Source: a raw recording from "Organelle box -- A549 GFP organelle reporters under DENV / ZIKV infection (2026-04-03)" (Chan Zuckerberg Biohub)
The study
Live A549 human lung adenocarcinoma cells, each well carrying one GFP-tagged organelle marker, were imaged in 3D every 6 h on a spinning-disk confocal, in two uninfected wells, one dengue-virus well and one Zika-virus well per marker.

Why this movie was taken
It is one of 8 fields from the dengue well (C1) of the LAMP1 set, which also has 9 Zika fields (D1) and 18 uninfected fields (A1, B1); the collection allows organelles to be compared across conditions. Left panel: GFP-tagged LAMP1, a lysosome marker, as a maximum projection that may not span the whole cell depth. Right panel: label-free phase of the same field, one plane, reconstructed from brightfield. 0.352 µm per pixel. Four frames, at 0, 6, 12 and 18 h after the first; filming began a few hours after virus was added, exact delay and dose not given. No channel shows which cells are infected. GFP is shown at gamma 0.7 with fixed contrast, and the brightest parts can saturate; bleaching, drift and focus are uncorrected. Cells can move, divide or detach unseen between frames. Fields of one well may overlap and are not independent replicates.

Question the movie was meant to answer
Do the amount, brightness or arrangement of LAMP1 signal, and the shape or number of cells, change over 18 h in the dengue-exposed well, and does any change differ from uninfected wells?

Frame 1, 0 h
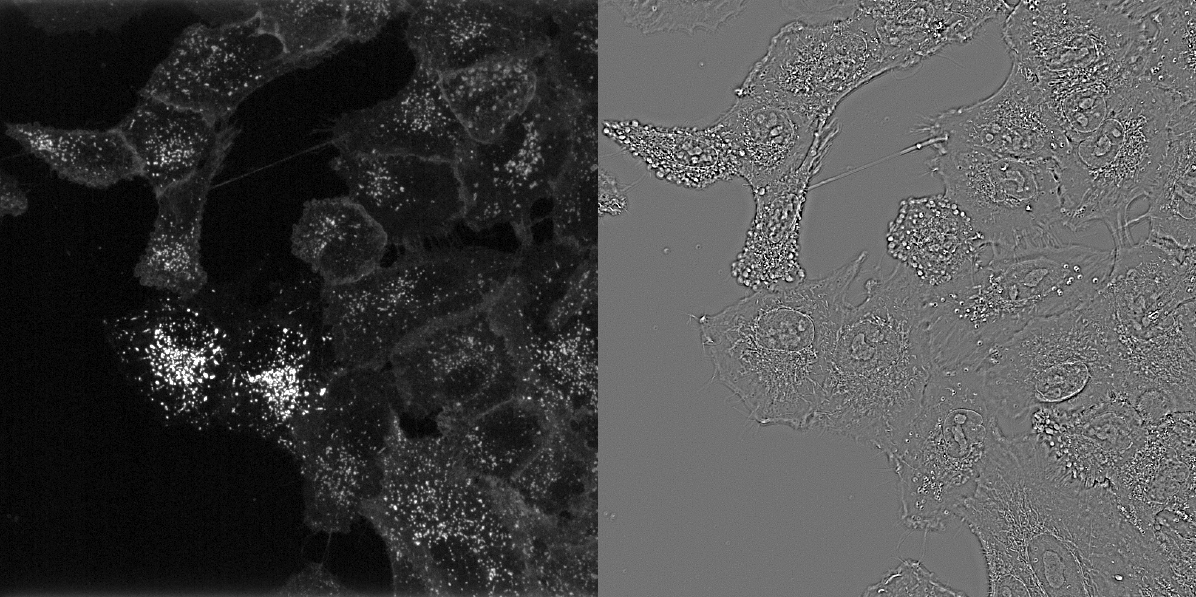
These A549 cells, a lung epithelial line, digest endocytosed and autophagic cargo in lysosomes, whose membranes are lined by the glycoprotein LAMP1. Lysosomes normally ride microtubules, gathering near the nucleus or spreading outward with nutrient state and stress. Dengue is known to enter by endocytosis, fuse from late endosomes (PMC2951369) and replicate on ER membranes while autophagy depletes lipid droplets (PMC3185800), so the experiment asks whether the lysosome pool and cell health shift over 18 h.

A few hours after virus addition, most cells are spread and attached in a patchy sheet, with intact nuclei and nucleoli. Their LAMP1 sits in scattered small puncta, densest around the nucleus, with a faint surface pool outlining cell borders and a thin process bridging a gap. Two flat neighbours carry far brighter, larger-looking, crowded puncta beside their nuclei; saturation may exaggerate this. They could be sisters inheriting high tag expression, or cells with more lysosomes. An uninfected field starts with a similar pair, so the state does not need infection.

Several other cells, including a rounded one and narrow ones at the island's edge, are packed with refractile granules, perhaps vacuoles or lipid droplets, yet have modest LAMP1. These granules are therefore probably not simply enlarged lysosomes. Granule-packed cells, rounded and spread, also occur in the uninfected wells, so this look is part of the culture and not a sign of dengue.

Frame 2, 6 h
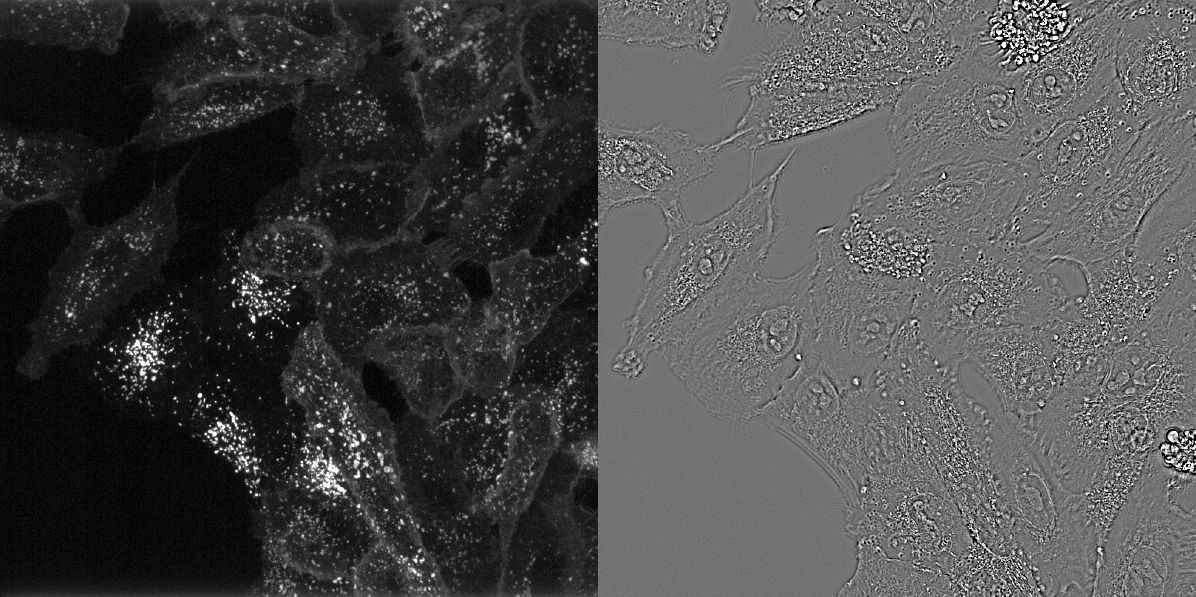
The bright-lysosome population has gone from two cells to about four. Compact perinuclear clusters now sit in separate flat cells, each with fewer resolvable puncta (roughly 60–105) than either original cell (about 140 and 190) and the same scarcity of surface LAMP1. The four clusters together carry about the same punctate LAMP1 as the original two did, within the limits of saturation. Division of both cells between frames, with lysosomes shared among daughters, would explain this and favours inherited high tag expression over a new virus-induced rise. Migration into the field or new upregulation remains possible.

Beside them, an elongated cell carries many bright puncta, some enlarged and ring-like, plus surface LAMP1. It is probably the moderately bright cell from below, moved inward; the rings suggest swollen endolysosomes.

The sheet has rearranged and partly filled its gap. Where narrow granule-packed cells stood at the edge, spread cells with visible nuclei now lie; if these are the same cells, that state is reversible. One granular cell persists beside a bright cluster, still with modest LAMP1. Two newly visible, coarsely knobbled, rounded cells may be dying. The larger, about 26 µm across and still tethered by fine fibres, could instead be a granule-packed cell that has rounded up, since such cells survive for hours in an uninfected well. Most cells remain attached, and infection cannot be assigned as the cause.

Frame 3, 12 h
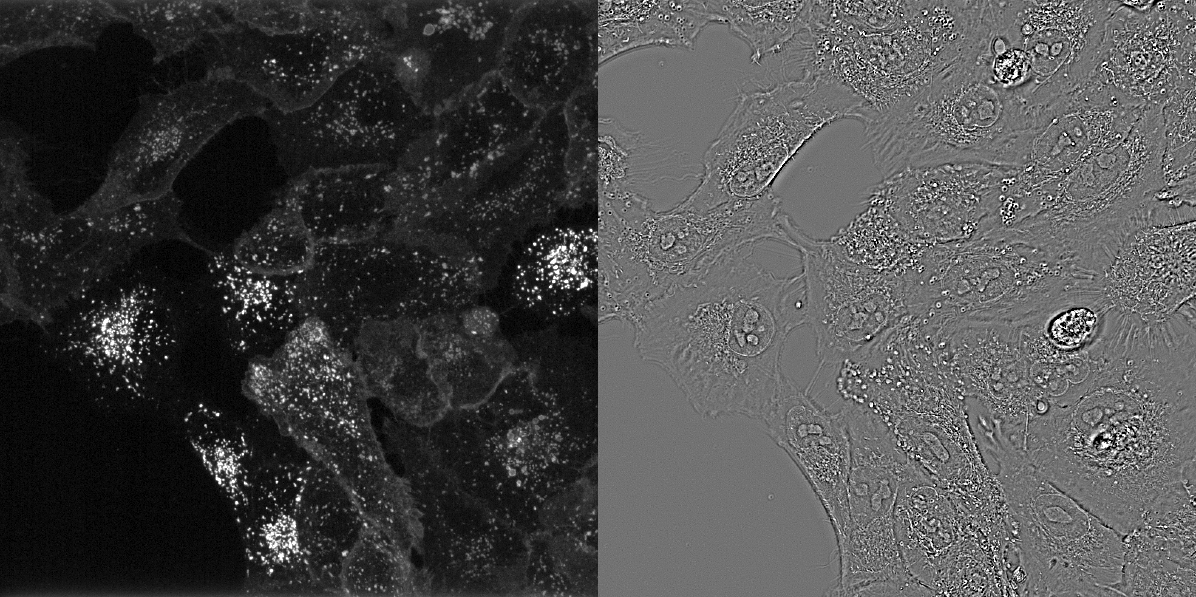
The bright-lysosome state looks stable. The four flat cells still carry dense clusters beside their nuclei, with little surface LAMP1 and no clear further rise, although saturation could hide one. This fits high tag expression inherited from a parent better than a progressive virus response. A fifth such cell, granular in phase, now lies at the opposite edge of the field. Because a few bright puncta were already there at 6 h, it probably crawled in.

The elongated cell changed most. It broadened into two lobes, and small LAMP1 puncta now fill that end, while the large ring-like bodies are no longer evident. The swollen endolysosomes may have been remodelled by fission or tubulation and carried outward on microtubules, so the swelling was probably transient, though focus could contribute.

The granule-packed cell beside a bright cluster persists. One rounded body appears shrunken, and another, smoother one lies within the sheet. The knobbled body at the edge of the field is gone, and a broad cell near its former place now holds coarse refractile material beside its nucleus, among LAMP1-lined rings of roughly 2–4 µm. These could be swollen endolysosomes or phagolysosomes holding debris, though no engulfment was seen. Most cells remain spread, so widespread death is not evident.

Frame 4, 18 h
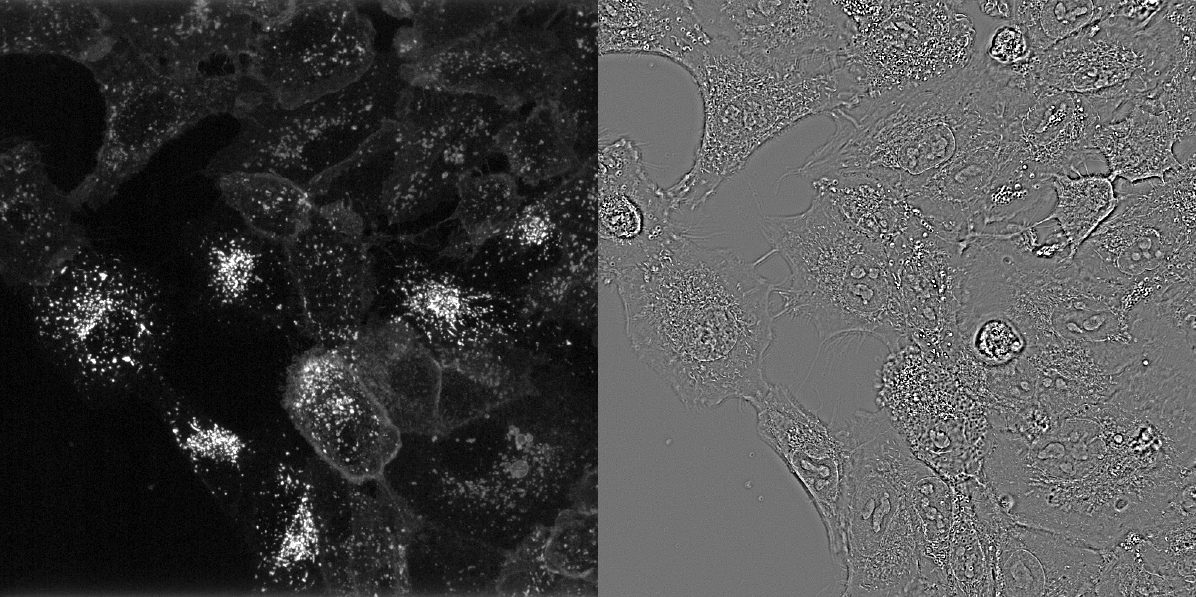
Bright-lysosome cells keep moving through the sheet. Three of the four flat cells hold compact perinuclear clusters of unchanged total LAMP1, while in the fourth, at the free edge, puncta now surround the nucleus over a wider area and their total has risen by about a fifth. Two more clusters lie farther inside the sheet. The larger is probably the former edge cell, which would have crawled about 45 µm in 6 h, with streaks of puncta radiating from it as if along microtubules. The smaller could be its daughter or another arrival, so inherited high tag expression remains the simplest explanation; the spreading cell may be enlarging its pool as it grows.

The two-lobed cell has drawn in to a compact, granule-packed oval with a thin trailing tail. Its lysosomes crowd one end, and its LAMP1-lined margin stands out more, as expected of a thicker cell. This may be tail retraction during migration or contraction under stress.

The broad cell now holds larger LAMP1 rings, two of them about 5–6 µm across. One lines a smooth, round vesicle visible in phase, so it is probably a swollen endolysosome or phagolysosome. The coarsest refractile lump lies about 10 µm away and has no LAMP1 ring, so it does not appear to be enclosed by lysosomal membrane.

Rounded bodies persist, another lies at the edge of the field, and one angular, contracted cell appears, but most cells stay spread. Uninfected fields show similar rounded and contracted cells at this time, so none of this is attributable to dengue.

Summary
A549 cells degrade endocytosed and autophagic cargo in lysosomes, which microtubule motors position near the nucleus or toward the periphery. Dengue is known to enter through late endosomes (PMC2951369) and engage autophagy (PMC3185800), so it could alter this pool. At 0 h, most cells were spread and carried modest, scattered LAMP1 puncta plus a faint surface pool, while two flat neighbours held far brighter perinuclear lysosomes. About four such cells were present by 6 h, together carrying about the same punctate LAMP1 as the first two, then five by 12 h and six clusters by 18 h. Division and migration probably explain the increase, but neither was caught in a frame. By 18 h one bright cell had spread its puncta around its nucleus and gained about a fifth in signal. The sheet rearranged and partly filled its gap. An elongated cell carried ring-like lysosomes at 6 h and small, dispersed puncta at 12 h, then contracted into a granular oval by 18 h. A broad cell showed coarse perinuclear material and small LAMP1 rings at 12 h, and rings of 5–6 µm by 18 h. A few rounded cells appeared from 6 h, yet most stayed attached.

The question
The movie answers this partly. LAMP1 amount and arrangement changed in individual cells: bright-lysosome cells increased from 0 to 6 h and more slowly to 18 h, and two cells remodelled their lysosomes (6–18 h). In the other cells LAMP1 drifted down slightly, with punctate signal per cell area about 17% lower at 18 h. The same measure fell by 20–43% in three uninfected fields, so bleaching, focus or crowding could account for it. Cells covered more of the field with time (about 68 to 79%), as they also did in those uninfected fields; cell number was not counted. Some cells changed shape and a few rounded, but widespread loss was not seen. Bright cells with little surface LAMP1, granule-packed cells and rounded bodies all occur in uninfected wells. Two other dengue fields had at most one bright cell, so this field's excess is probably local. No dengue-specific difference is evident, but with six fields examined and no infection marker, a small one or one confined to infected cells cannot be excluded.

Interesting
1. The bright-lysosome cells show fainter surface LAMP1 than their neighbours in every frame, and so does a bright pair in an uninfected well. Newly made LAMP1 largely passes through the plasma membrane before endocytosis (PMC13193097), so higher expression alone should not lower the surface pool. A distinct clone with altered sorting or a different tag level is likely. The pattern is fairly clear and independent of infection, its cause uncertain. Test with antibodies to surface and total LAMP1 in sorted bright and dim cells.

2. Enlarging LAMP1 rings near coarse material in the broad cell (12–18 h) could be phagolysosomes digesting dead neighbours, or swollen autolysosomes. A knobbled body lay close by at 6 h and was gone by 12 h, and airway epithelial cells can ingest apoptotic cells (PMC7448217). Yet at 18 h the coarsest lump had no ring. Confidence is low, since no engulfment was seen. Test with pHrodo-labelled dying cells, LC3 and imaging every few minutes.

3. Granule-packed cells have modest LAMP1, and spread cells later occupy the positions of some. In an uninfected well, a rounded granule-packed cell stayed attached for 18 h and elongated, so the state is neither death nor dengue-specific. The granules could be lipid droplets or non-lysosomal vacuoles. Confidence is moderate that they are not mainly lysosomes, low to moderate for reversibility. Test with BODIPY, dextran uptake and continuous tracking.

